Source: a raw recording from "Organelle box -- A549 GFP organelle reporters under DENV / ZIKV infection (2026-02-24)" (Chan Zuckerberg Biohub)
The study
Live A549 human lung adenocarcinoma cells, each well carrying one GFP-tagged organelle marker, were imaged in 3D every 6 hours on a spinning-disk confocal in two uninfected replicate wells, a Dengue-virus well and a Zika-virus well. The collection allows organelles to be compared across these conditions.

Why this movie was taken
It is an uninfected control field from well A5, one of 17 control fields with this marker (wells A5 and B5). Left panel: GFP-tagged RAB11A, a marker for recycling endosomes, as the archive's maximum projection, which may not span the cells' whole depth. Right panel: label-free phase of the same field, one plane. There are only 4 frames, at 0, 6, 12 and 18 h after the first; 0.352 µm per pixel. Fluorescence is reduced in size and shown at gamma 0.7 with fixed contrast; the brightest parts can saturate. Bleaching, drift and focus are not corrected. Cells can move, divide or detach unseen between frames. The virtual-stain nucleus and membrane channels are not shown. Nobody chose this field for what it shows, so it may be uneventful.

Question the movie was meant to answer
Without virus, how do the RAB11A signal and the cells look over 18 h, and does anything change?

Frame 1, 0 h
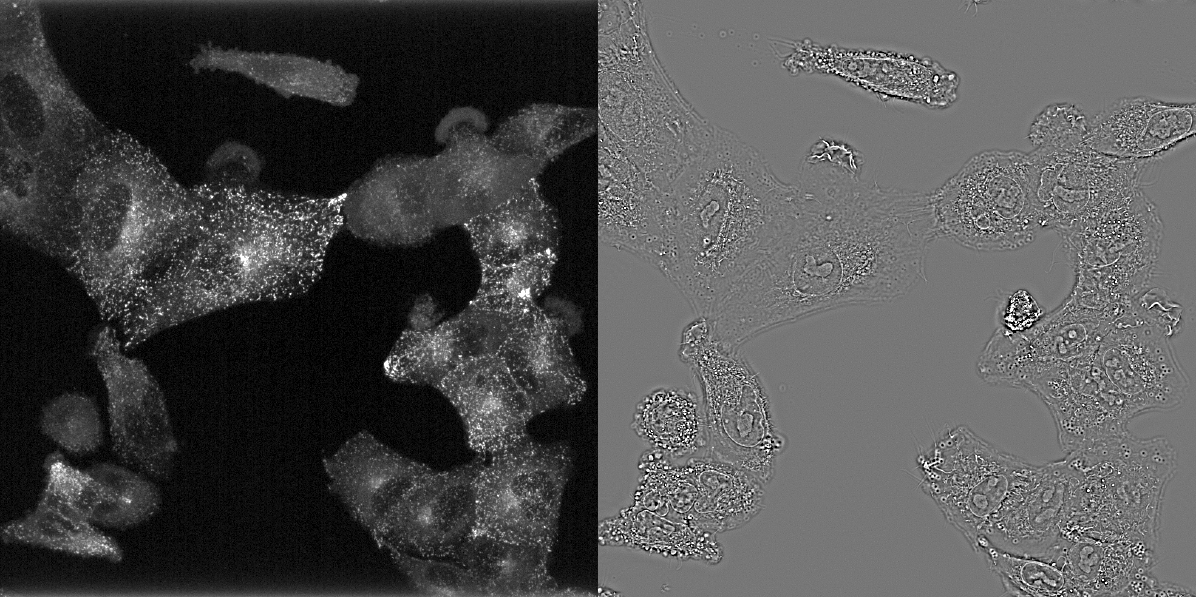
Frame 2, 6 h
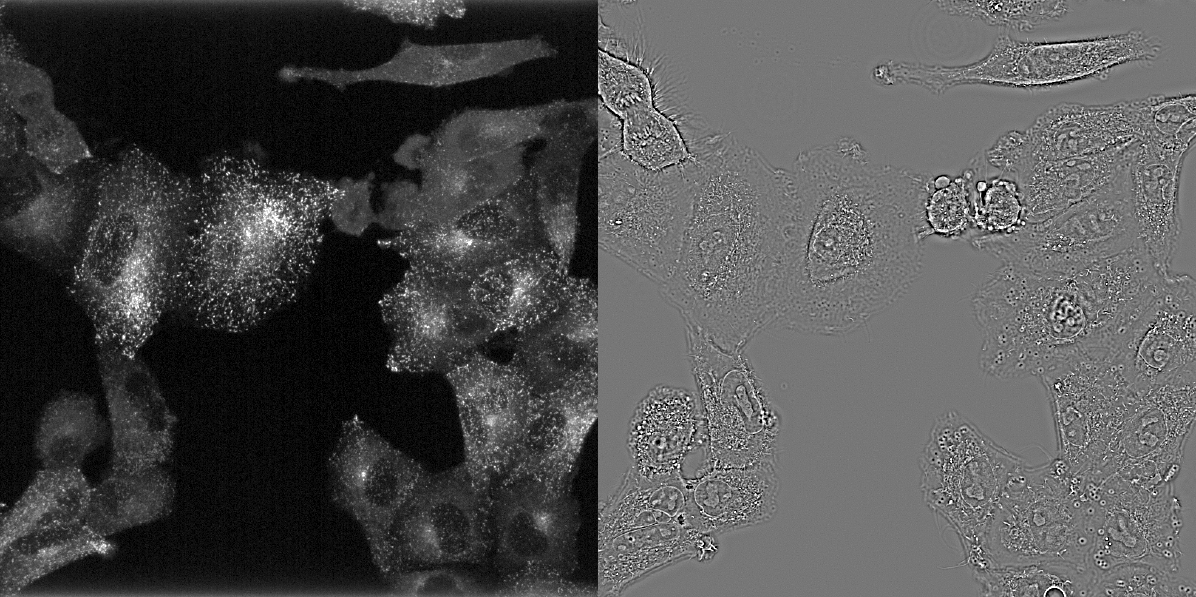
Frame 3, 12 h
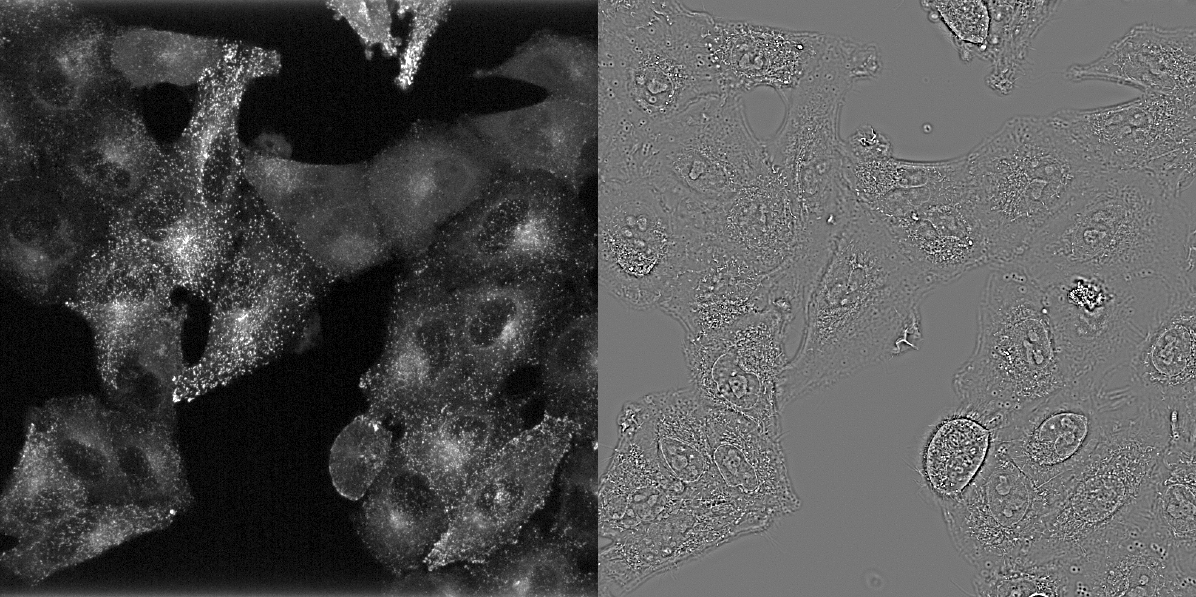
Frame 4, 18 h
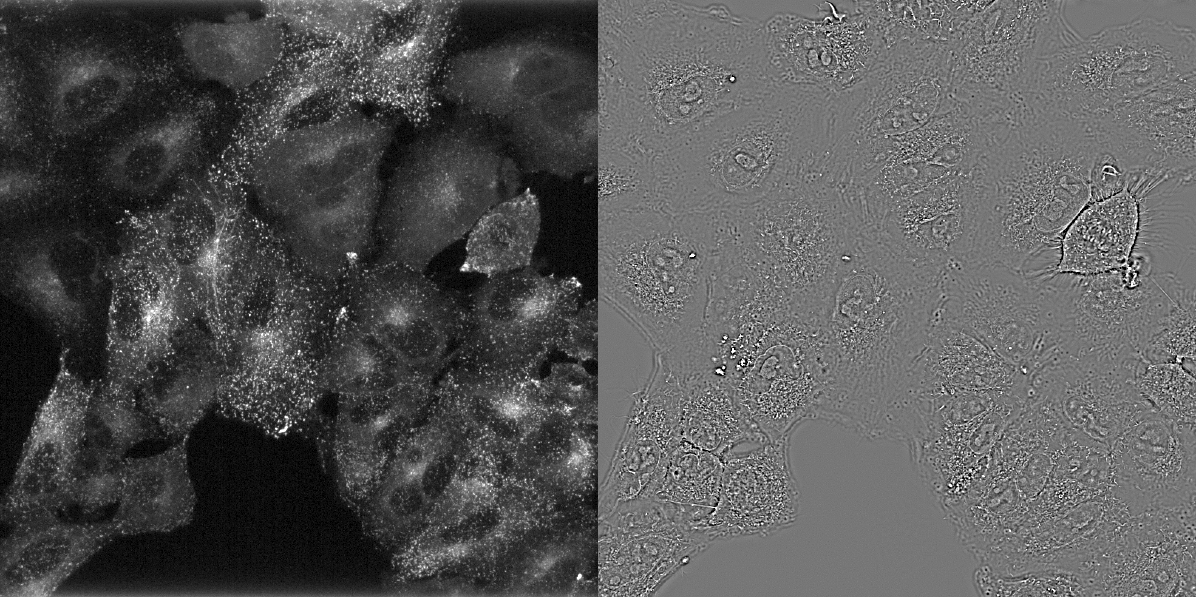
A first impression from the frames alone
Two RAB11A states persist side by side, and hazy cells tend to adjoin one another. Seen: some cells carry mostly diffuse RAB11A signal with few resolved puncta, while immediate neighbours have hundreds of puncta. The mixture persists in all four frames, through rounding, flattening and contact, and the hazy cells often lie together. Known: RAB11A attaches to membrane in its GTP-bound form and can be extracted in its GDP-bound form. Inference: a heritable or slowly changing difference in membrane-bound RAB11A, in tagged-allele expression or in endosome size would give such clonal patches. Persistence in flat cells weakens simple rounding as the cause. A mixed cell line (tagged and untagged clones, with the haze being autofluorescence) is a mundane alternative that would matter for every comparison made with this marker.

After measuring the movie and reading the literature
Some RAB11A reporter cells glow without endosome dots
In an uninfected field, 22 of 80 measured cell views show an even glow instead of RAB11A dots, and in one probable division both daughters keep it; the cause is untested, and a faulty tag in part of the cell line is a likelier guess than a new endosome state.

What is missing comes first: no untagged control, antibody stain, genotype or z-stack is available, so the cause is untested. What is seen is a difference between neighbouring cells of one uninfected field.

RAB11A sits on recycling endosomes, so tagged cells should show dots. Of 80 measured cell views (recurring cells, labelled by eye), 22 show an even glow with few dots. Their strong spots per 100 µm² have a median of 0.86 against 17 in 31 puncta-rich views. At matched brightness the punctate share is 0.10-0.17 against 0.21-0.27, with unassigned cells between at 0.16-0.23. Bright artificial spots are recovered 88-99% of the time, faint ones 25%, so faint dots may be hidden.

Hazy cells occur in 4 of 4 frames. All 11 same-name links stay hazy, but no single cell was followed for 18 h and links rest on position. In one probable division a hazy cell gives two hazy daughters, seen until 18 h. Against persistence, the lower-left hazy round cell has no hazy counterpart at 12 or 18 h. Clustering is above chance in 4 of 4 frames but below p = 0.05 in only one, and sisters contribute. Two separate states are favoured on a log scale, not a linear one. So "two persistent states" is narrower than the first reader wrote: a persistent mixture with intermediates.

On cause, the evidence is mixed. Glow over the nucleus is seen in five main-field hazy cells (0.88-1.03), but two hazy cells of the second A5 field read 0.68 and 0.82, and two puncta-rich cells read 0.82 and 1.00. Projection adds light from above and below. Blurring puncta-rich cells by only 0.5-0.7 µm would mimic hazy contrast, so the projection could produce it; sharp phase, small sharp specks and sharp neighbours argue against this without excluding it. One probably untagged cell in B5 reads 44-60 against a hazy median of 144, which argues against autofluorescence. Smooth areas recur in 1 of 5 other movies, the same well, and are at most 2.5% elsewhere.

My best guess is a minority subclone with a soluble tagged product. Unprenylated EGFP-Rab5a gives this pattern, and imprecise integration at RAB11A is common in RPE1. Nothing here tests it, and how this line was made is not recorded. If right, this is ordinary reporter heterogeneity; its practical use is to check for hazy cells before counting puncta between conditions.

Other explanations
1. Thickness, focus or projection depth. About 18%. For: blurring puncta-rich cells by 1.5-2 px (0.5-0.7 µm) lowers median contrast from 0.26 to 0.13-0.105, matching hazy cells (0.123); a projection missing the puncta layer, or thick cells, could do this and raise nuclear signal; the lower-left hazy cell was rounded. Against: flat hazy cells sharp in phase lie beside sharp puncta in the same projection and show some small sharp specks. Phase is another plane measure and does not prove GFP focus.
2. Reversible or slowly changing RAB11A state (GDP-bound, extracted by GDI). About 15%. For: perinuclear cloud, intermediates, the possible lower-left switch. Against: nuclear filling in the main field (Rab-GDI entering nuclei poorly is inference), one probable division, near absence elsewhere.
3. Continuous expression or endosome-size variation. About 10%. For: linear BIC, intermediates. Against: at matched brightness the punctate fractions of hazy and puncta-rich cells do not overlap, though labels were by eye.
4. Untagged cells with autofluorescence. About 7%. For: one smooth flat, probably tag-negative cell in B5_2. Against: it reads 44-60 in frames 1-2, hazy median 144, range 87-197; n=1, no untagged control.

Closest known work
Nearest: PMC12075812 (opened by passages), N-terminal mNeonGreen tagging of RAB11A in RPE1 with long-read sequencing; imprecise integration nearly half of events even with NHEJ inhibition. Same: gene and possible cause. Differs: RPE1, known method; passages read describe no diffuse RAB11A cells and most positive cells looked correct. Left as new: only the sight of diffuse RAB11A cells in this A549 line and one probable inheritance.
PMC2908739 (opened by passages): blocking prenylation sends EGFP-Rab5a, Rab1a, Rab27a to nucleus and cytoplasm. Same: pattern. Differs: drug, transient expression, other Rabs.
PMC10226222 (opened by passages): mis-integration with mNG donors in RPE1, expected localization in all positive cells.
PMC6946661 (opened by passages): GFP-RAB11A puncta in stable A549; no hazy cells mentioned in passages read.
PMC6548291 (abstract only): GDI extraction of Rab5.

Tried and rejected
Low-threshold spot counts separated cells poorly because noise peaks count anywhere. Noise correction used a hand-set curve near the lower envelope of tiles that include hazy cells. Clustering only weakly supported. Nuclear ratios from single placements replaced by medians over shifts; this weakened the contrast. Blur simulation does not exclude defocus. Saturation is below 0.11% of pixels. Frames are not repeated. Image reduction and compression affect neighbours alike and cannot create cell-shaped patches, but hide faint dots. The other 12 unlisted control fields could not be opened.

